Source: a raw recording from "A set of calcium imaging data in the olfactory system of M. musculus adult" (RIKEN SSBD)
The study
The authors use in vivo two-photon GCaMP imaging at several stages of the adult mouse olfactory system, comparing activity during nasal airflow and during odors at several dilutions.

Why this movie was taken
It is one trial of a series that also includes increased-airflow trials; this one is labelled amyl acetate 1:2000 (inferred from 'aa2000'). The field is olfactory bulb glomeruli, with signal inferred to be from mitral/tufted cell dendrites; the GCaMP variant is not recorded. Artificial sniffing, about one cycle per 0.6 s, is inferred. Stimulus times are not recorded; onset near 43 s is inferred from other trials, and the offset is unknown. Both panels show the same 485 x 24 µm strip. Top: gray fluorescence. Bottom: dF/F against the mean of 36-41 s (black no change; red +30%, yellow +80%, white +150% or more; blue -25%, cyan -50%), blurred by 4 µm. Frames are 0.105 s apart, each the mean of 3 scans, from 36.0 to 63.9 s of a 70 s recording. There is no motion or bleaching correction, so tissue shifts or fading can mimic signal changes. No individual glomerulus is labelled.

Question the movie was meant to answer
Does fluorescence in this strip change around the inferred odor time, where, in which direction, and with what time course relative to the sniff cycle?

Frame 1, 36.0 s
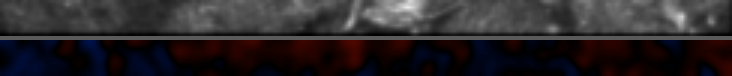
Mitral and tufted cells, the output neurons of the olfactory bulb, are probably what carries GCaMP here. Each sends an apical dendrite into a glomerulus, where its tuft takes glutamate from the axons of sensory neurons that share one odorant receptor. Spikes and synaptic input raise dendritic calcium, so GCaMP fluorescence reports each glomerulus's output activity, smoothed by the indicator's kinetics. Periglomerular and short-axon cells inhibit the tufts and the sensory terminals, so an odor can raise calcium in some glomeruli and lower it in others. In other work, airflow alone also drives the bulb, because many sensory neurons respond to mechanical pressure; the inferred artificial sniff would therefore supply a rhythmic background. The trial asks how dilute amyl acetate changes that activity.

Now the bulb is in its pre-odor state, about 7 s before the inferred onset. Dendritic neuropil forms diffuse patches with darker gaps, probably glomeruli and the spaces between them, and one especially bright patch has thin processes beside it. Calcium sits close to baseline: broad stretches are slightly above the mean and others slightly below, all weakly. These could be sniff-phase or spontaneous fluctuations, noise or small tissue shifts; one frame cannot separate them.

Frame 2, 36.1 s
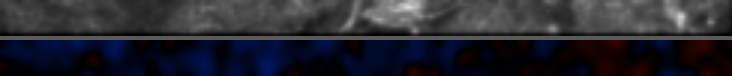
The bulb is still in its pre-odor state, and no glomerulus shows a distinct response. The dendritic neuropil on one side of the bright patch, which was up to about 4% above its baseline mean, is now about 4% below it. Neuropil at the far end of the strip stays weakly above.

Mitral and tufted calcium could be falling between inhalations, when sensory input pauses, but one step of about 0.1 s cannot show a sniff rhythm. The speed of the drop does not rule this out: in anesthetized mice, GCaMP6f signals in many tufted cells follow each sniff (PMC7378796). The dip crosses patches and gaps without following any glomerular outline, yet the tissue has not visibly slid sideways, so noise and a small focus shift are the main alternatives to calcium. A sniff-driven signal should recur about every 0.6 s in the same glomeruli.

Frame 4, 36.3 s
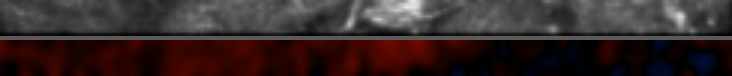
The bulb is still in its pre-odor state, but the dendritic neuropil on one side has swung back from about 4% below its mean to about 7-10% above it within 0.2 s. The far end of the neuropil on that side and the bright patch recover first; the stretch between them follows a frame later. Neuropil at the opposite end of the strip drifts from weakly above toward baseline or just below.

An inhalation could raise calcium in many tufts together, as airflow-driven sensory terminals release glutamate. Much of this side has gone high, low and high again in about 0.3 s, roughly half the inferred sniff cycle, but the first high was only a few percent and may be noise. Only this side rises, while the opposite end barely changes, and the tissue keeps its place to within about 0.1 µm. Sideways movement therefore explains little of the change. A tilt of the focal plane could still contribute, and one rise does not establish a sniff rhythm.

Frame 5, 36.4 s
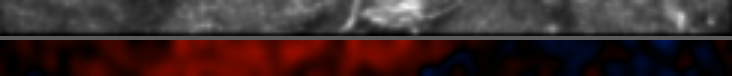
Before the odor, the mitral and tufted tufts in the middle of the strip are probably entering a brief calcium rise driven by airflow. Fluorescence climbs further in the neuropil beside the bright patch and stays up in the patch itself, at roughly 10-15% above baseline, while the far end of that side stays lower, near 4%. Neuropil beyond the patch stays near or slightly below baseline. The rise is therefore becoming regional, as expected if glomeruli differ in how strongly airflow drives their sensory input, or in how much local inhibition restrains them.

A second consecutive increase makes single-frame noise less likely, and the patch and its thin process keep the same shape and place. The thin process rises by about the same amount, so it may be a dendrite of an airflow-driven cell. Still, the rise also covers dimmer tissue between patches, so out-of-focus neuropil signal or a small focus shift could contribute. Recurrence in this same region about 0.6 s later would favour sniff-driven activity, although breathing-linked movement could also repeat.

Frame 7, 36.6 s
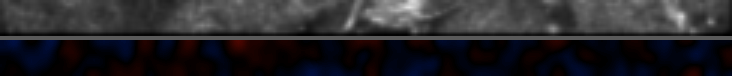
The mitral and tufted tufts in the middle of the strip have ended their brief pre-odor rise, probably as airflow-driven glutamate release paused between inhalations and the dendrites cleared calcium. Fluorescence in the bright patch and its neighbouring neuropil weakens, then falls to about the baseline mean within 0.2 s. The far end of that side loses its signal first, leaving for a moment an elevated region that stops near the dark gap bordering the neighbouring neuropil. Tissue beyond the bright patch stays near its mean throughout.

That edge suggests glomeruli coupled differently to airflow, and the patch and its thin process hardly move. A fall this quick is compatible with a fast GCaMP and small, brief calcium transients, although a focus shift cannot be excluded from one cycle. The mean probably averages over sniffs, so reaching it need not mean calcium is at its lowest. The rise and fall fit within one inferred sniff; a return near 37.0 s would test the rhythm.

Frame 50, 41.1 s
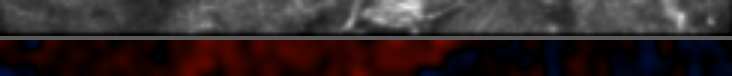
The mitral and tufted tufts on the bright patch's side have kept up a regular rhythm and are now in another brief rise before the inferred odor onset, with no lasting change in baseline. Their calcium cycles every 0.60 s, swinging about 14 points in the mid-strip neuropil, the bright patch and the thin process beside it, about 7 points at the far end, and only about 1 point beyond the patch. This matches airflow repeatedly driving glutamate release from sensory terminals, with dendrites clearing calcium in between. At the latest low point much of this side drops below its mean, confirming that the mean averages over sniffs.

The far-end neuropil falls about 0.1 s ahead of the middle and begins recovering first. Differences in sensory latency or local inhibition between glomeruli could explain this. The rhythm stops sharply at the patch's outer edge while structured tissue just beyond it stays steady, and nothing slides sideways in step, so sniff-driven calcium is much more likely than movement. A breathing-linked focus shift confined to one side remains possible, and any odor effect must be judged against this rhythm.

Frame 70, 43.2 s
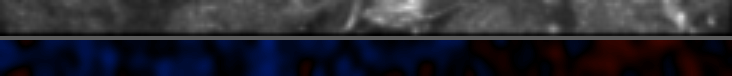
The mitral and tufted tufts are still following the airflow rhythm as the inferred odor onset passes, with no odor response yet. On the bright patch's side, calcium is lowest near 42.7 s. It recovers first at the far end, peaks weakly across the middle near 43.0 s, and is below its mean again by 43.2 s, about one inferred sniff. This low is therefore probably the pause between inhalations rather than odor-evoked inhibition. Odor may not have reached the epithelium, and transduction and synaptic relay add further delay.

Neuropil beyond the patch does not simply stay near its mean, as I wrote earlier: it is weakly high when the patch's side is low, and slightly low near 43.0 s. Longer sensory latency or inhibition during inhalation could offset its phase, but a rocking focal plane could too. A brief rise along the thin process and the patch's lower edge at 43.1 s hints at some movement.

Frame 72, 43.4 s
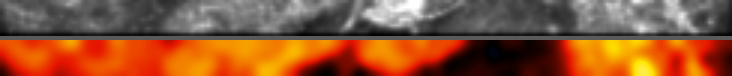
The mitral and tufted tufts now begin a strong calcium response, probably to the first inhalation carrying amyl acetate. Within 0.2 s of the low point, the bright patch and the neuropil on its side climb from just below their mean to roughly 40-65% above it, about four times the earlier sniff-linked peaks. Neuropil at the strip's opposite end, which had shown almost no sniff rhythm, reaches about 50-80%. Odor-activated sensory axons are probably releasing more glutamate than airflow alone evoked.

Extra airflow could supply part of this on the patch's side: in a companion trial of the same strip with increased airflow, that side rises about 25% at the same moment, but the opposite end only about 10%. The opposite end is therefore the clearer sign of odor.

The neuropil just beyond the bright patch stays near its mean, between sharp borders with the responding tissue. Its receptor may bind this odor poorly, or inhibition may cancel its input. I earlier treated everything beyond the patch as one region, but it contains at least two differently tuned ones. The far end on the patch's side, which led the sniff rhythm, now lags slightly.

Structures hold their positions, so movement alone is unlikely. Whether calcium outlasts this sniff remains open.

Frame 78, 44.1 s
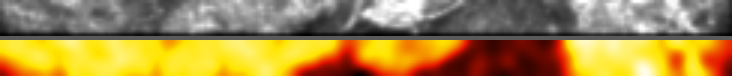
The odor-driven glomeruli now follow the sniff while their calcium builds from one cycle to the next. Mitral and tufted tufts across the patch's side and the opposite end peak near 43.6 s, sag by 43.9 s, then climb past that first peak by 44.1 s. The mid-strip and far-end neuropil then average about 93% above baseline, the opposite end about 108%, and the bright patch only about 65%. The trough comes about one inferred sniff after the last, but stays some 40-65% above baseline. Calcium therefore outlasts the sniff: a second odor-laden inhalation probably adds to uncleared calcium and slow GCaMP decay, and input may also be strengthening as odor accumulates.

The glomeruli differ in timing. The middle and bright patch fall first, while much of the far-end neuropil stays high through the trough, reversing its earlier lead; later sensory input or weaker inhibition could explain this.

Neuropil just beyond the patch creeps up to about 12% with no dip when its neighbours fall, so scattered light from them cannot be the whole cause. A weak, slow response is possible, but not necessarily to odor: in the companion airflow trial this same region rises about 14%. Focus drift remains possible.

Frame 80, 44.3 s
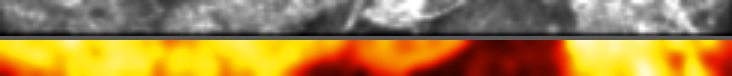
The odor-driven glomeruli have reached the crest of this second odor-laden sniff and are starting to come down. The bright patch turns first: its tufts peak at about 67% near 44.1 s and are just past their maximum at 44.2 s, when the neuropil on its side (about 97%) and the opposite end (about 117%) crest. By 44.3 s all of them are falling, the patch to about 57%, its neighbouring neuropil to about 83-89% and the opposite end to about 109%.

The patch also fell early after the first odor sniff, so this timing is probably a property of that glomerulus. Its sensory input may end sooner, or periglomerular and short-axon cells may restrain it faster. The opposite end keeps the largest share of its peak and may receive slightly later or more prolonged input. The patch's high resting fluorescence could make its relative change look smaller, but cannot by itself explain the earlier turn.

Neuropil just beyond the patch edges up to about 13-14%, so the slow, small rise there has continued through this crest without following the sniff closely.

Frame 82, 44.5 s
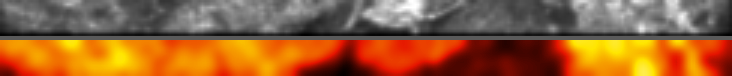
The second odor-laden sniff is now ending in all the responding glomeruli, probably because sensory terminals release less glutamate between inhalations while the dendrites clear calcium. Over 0.2 s the neuropil on the bright patch's side drops from roughly 83-89% above baseline to about 57-62%, the patch from about 57% to 39%, and the opposite end from about 109% to 74%. Each loses close to a third of its signal, so the regions now decline together and in proportion. The clear fall at the opposite end also shows that the indicator there was not simply pinned at its upper limit.

This low comes about 0.6 s after the 43.9 s trough and remains well above baseline, as expected if calcium from successive sniffs overlaps.

The dark gap beside the patch falls almost to its mean, so much of its signal is probably out-of-focus or scattered light from its bright neighbours. The weakly responding neuropil beyond the patch eases only from about 14% to 10%. It pulses far less with the sniff than its raised level would predict if it merely borrowed its neighbours' light, so a small slow response or a focus change there still needs explaining.

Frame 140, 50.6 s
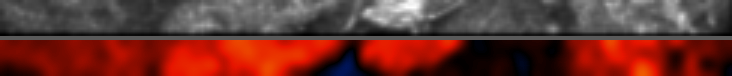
The odor response persists about 7 s after it began, but the mitral and tufted tufts now clear much more of their calcium between sniffs. At the 50.5 s trough the bright patch falls to roughly 13% above baseline and much of its neighbouring neuropil to about 20%. The next rise is under way by 50.6 s. The patch has kept swinging about 28 points per sniff ever since the first odor sniffs, now peaking near 45%, so mainly its standing elevation has faded while each inhalation still drives it about twice as strongly as before the odor.

Decline differs by glomerulus. Mid-strip neuropil still peaks near 55-60%, with a swing only modestly smaller than before, while the far end and opposite end, earlier among the strongest, now peak near 38% and 50% and have lost about a third or more of their swing. Sensory adaptation, inhibition of sensory terminals or falling odor could explain this; uniform bleaching could not. The far end and opposite end run about 0.05 s behind the patch in each sniff.

The weakly responding neuropil has slowly sunk back to within a few percent of its mean. The dark tissue and thin process beside the patch dip to about 12% below their mean only at the trough and recover with the next inhalation, so they keep a sniff rhythm rather than a lasting loss.

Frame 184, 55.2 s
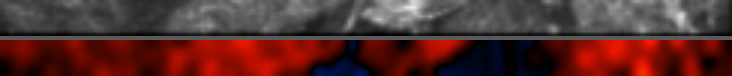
The odor-driven tufts are still pulsed by each sniff, and the response has shrunk only modestly over the last 4.6 s. Mid-strip neuropil now peaks near 45%, against 55-60% earlier, and the bright patch near 35%. Their swings are still about twice the pre-odor ones, so odor is probably still reaching the epithelium, although lingering odor after its offset could do the same.

The glomeruli differ in how they hold calcium. The patch falls to about 8% at 54.7 s, peaks near 33% by about 54.9-55.0 s and is back to roughly 12% by 55.2 s, so most of its signal is phasic. The opposite end swings only between about 18% and 38%, reaching its trough slightly later. Longer sensory input, or weaker inhibition between inhalations, could sustain it; indicator kinetics alone would not easily explain such a regional difference.

Weakly responding neuropil beyond the patch stays within about 2% of its mean, even at its neighbours' peak, with only a small patchy dip in the latest frames. That is no clear sign of inhibition there; it shows mainly that this glomerulus takes little part in the response.

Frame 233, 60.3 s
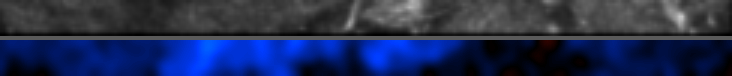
The odor response has ended, and the tufts that airflow drives have fallen below their pre-odor calcium level. From about 55.2 s calcium keeps dropping through the moment when the next sniff peak was due, near 55.5 s. The bright patch crosses its mean at 55.3 s, the mid-strip by 55.4 s, and by 55.9 s they are about 20-27% below it; the opposite end only drifts back to its mean by 55.8 s. Odor probably stopped reaching the epithelium around 55.2-55.5 s, some 12 s after the response began. The patch reaches about -30% near 56.4 s and has recovered to about -20% by 60.3 s, while mid-strip stays near -23%, the far end near -10% and the opposite end near -7%.

The sniff rhythm in the patch and mid-strip almost vanishes at first (under 2 points) and then partly returns, to about 3-4 points before 60 s. The thin process beside the patch keeps a swing of about 10 points, so a pause in the artificial sniff is unlikely. Adapted sensory neurons, or lingering inhibition of terminals and tufts, fit better.

The deepest loss lies where airflow drove the clearest pre-odor rhythm, so airflow-driven input was probably maintaining part of the resting calcium. A similar, smaller drop on this side at the same time follows the companion airflow trial, so it need not be caused by odor. Weakly responding neuropil stays near its mean, so uniform bleaching cannot account for the pattern; a focus shift could contribute.

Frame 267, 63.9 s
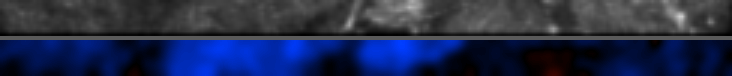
The mitral and tufted tufts are still below their pre-odor calcium level, with almost no further recovery in 3.6 s. The bright patch and mid-strip neuropil stay about 18-24% below their mean, the far end is about 8-10% below, the opposite end about 5% below, and the weakly responding neuropil remains near its mean.

The sniff rhythm survives and has strengthened: in the patch and mid-strip, calcium is low near 63.1 s, higher by 63.5 s, lowest again at 63.7-63.8 s and rising by 63.9 s. The cycle is again 0.60 s, and the swing over the last 2 s is about 6-7 points, roughly half that before the odor and more than earlier in this period. Airflow is therefore still driving these glomeruli, but weakly. Adapted sensory neurons or prolonged inhibition of their terminals could leave them in this state; recovery of the pulse ahead of the resting level would suit a slowly fading restraint.

The thin process in the dark gap also pulses strongly, by about 11 points, in step with its neighbours. A plateau this steady outlasts a brief rebound after odor, but slow focus drift cannot be excluded, and whether the tufts recover fully is not shown.

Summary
Sensory axons sharing one odorant receptor converge on a glomerulus and release glutamate onto mitral and tufted dendrites; GCaMP, inferred to be in these tufts, reports the resulting calcium. Before odor (36.0-43.2 s), calcium on the bright patch's side rose and fell by about 14 points every 0.60 s, probably driven by airflow, while tissue beyond the patch stayed almost steady. From 43.3-43.4 s, tufts there and at the opposite end responded strongly. Calcium built over the first two odor-laden sniffs to about 95% in the mid-strip and far end, 117% at the opposite end and 67% in the patch, because it had not cleared between inhalations. By 50.6 s peaks had fallen to about 40-60%, probably through adaptation or inhibition, while sniff modulation continued. The response collapsed from about 55.2 s, and within 0.7 s the patch and mid-strip were 20-27% below baseline with almost no sniff rhythm. The patch reached -30% and recovered to about -20%; by 63.9 s roughly half the rhythm had returned. The opposite end settled only about 5% low.

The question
The movie answers mostly yes. Fluorescence clearly rises just after the inferred onset (43.4 s) on the bright patch's side and at the opposite end, while neuropil between them rises only about 12-14%, slowly and with little sniff rhythm. The main rise builds over two sniffs (43.6 and 44.2 s), pulses every 0.60 s, declines gradually and ends near 55.3 s, about 12 s after it began. A decrease follows, deepest in the patch and mid-strip. Tissue moves less than about 1 µm, and regional differences argue against movement or uniform bleaching. A companion trial of this strip with increased airflow helps: the patch's side rises about 30-35% at the same time but fades within about 3 s, the opposite end reaches only about 17%, and the same side later falls 15-20% below baseline. The large opposite-end response and the sustained drive are therefore best explained by amyl acetate, whereas part of the early rise and the late decrease on the patch's side could come from airflow-sensitive input. Sniff and valve times are unrecorded, so absolute phase and latency are unknown, and each condition is one trial.

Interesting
1. The late decrease is deepest where pre-odor sniff modulation was clearest, not where odor responses were largest, and a smaller version follows the airflow trial. Strong stimulation may leave airflow-sensitive sensory neurons adapted, or their terminals inhibited, lowering an airflow-maintained resting calcium. The thin process beside the patch keeps pulsing, which argues against a pause in airflow. High confidence in the pattern, low in the cause; focus drift remains possible. Test: longer recordings with a structural marker, constant-flow blank trials, and GABA-B receptor blockade at the terminals.

2. The bright patch keeps a nearly constant swing of about 28 points per sniff while its average level halves, and it runs about 0.05 s ahead of the far and opposite ends. The opposite end's swing halves instead. Glomeruli may differ in input duration, adaptation or local inhibition. High confidence in the measurements, low in the mechanism. Test: record sniff phase over repeated trials and image sensory terminals alongside tufts.

3. Weakly responding neuropil borders strong responders sharply, yet rises slowly by about 12-14% in this trial and by as much with extra airflow, and pulses too little for scattered light to explain it all. It may have weak, unselective input, or share a slow focus change. It never falls clearly below baseline during odor, so inhibition is not shown. High confidence that it is not odor-selective here. Test: other odors and concentrations, and a calcium-independent reference label.

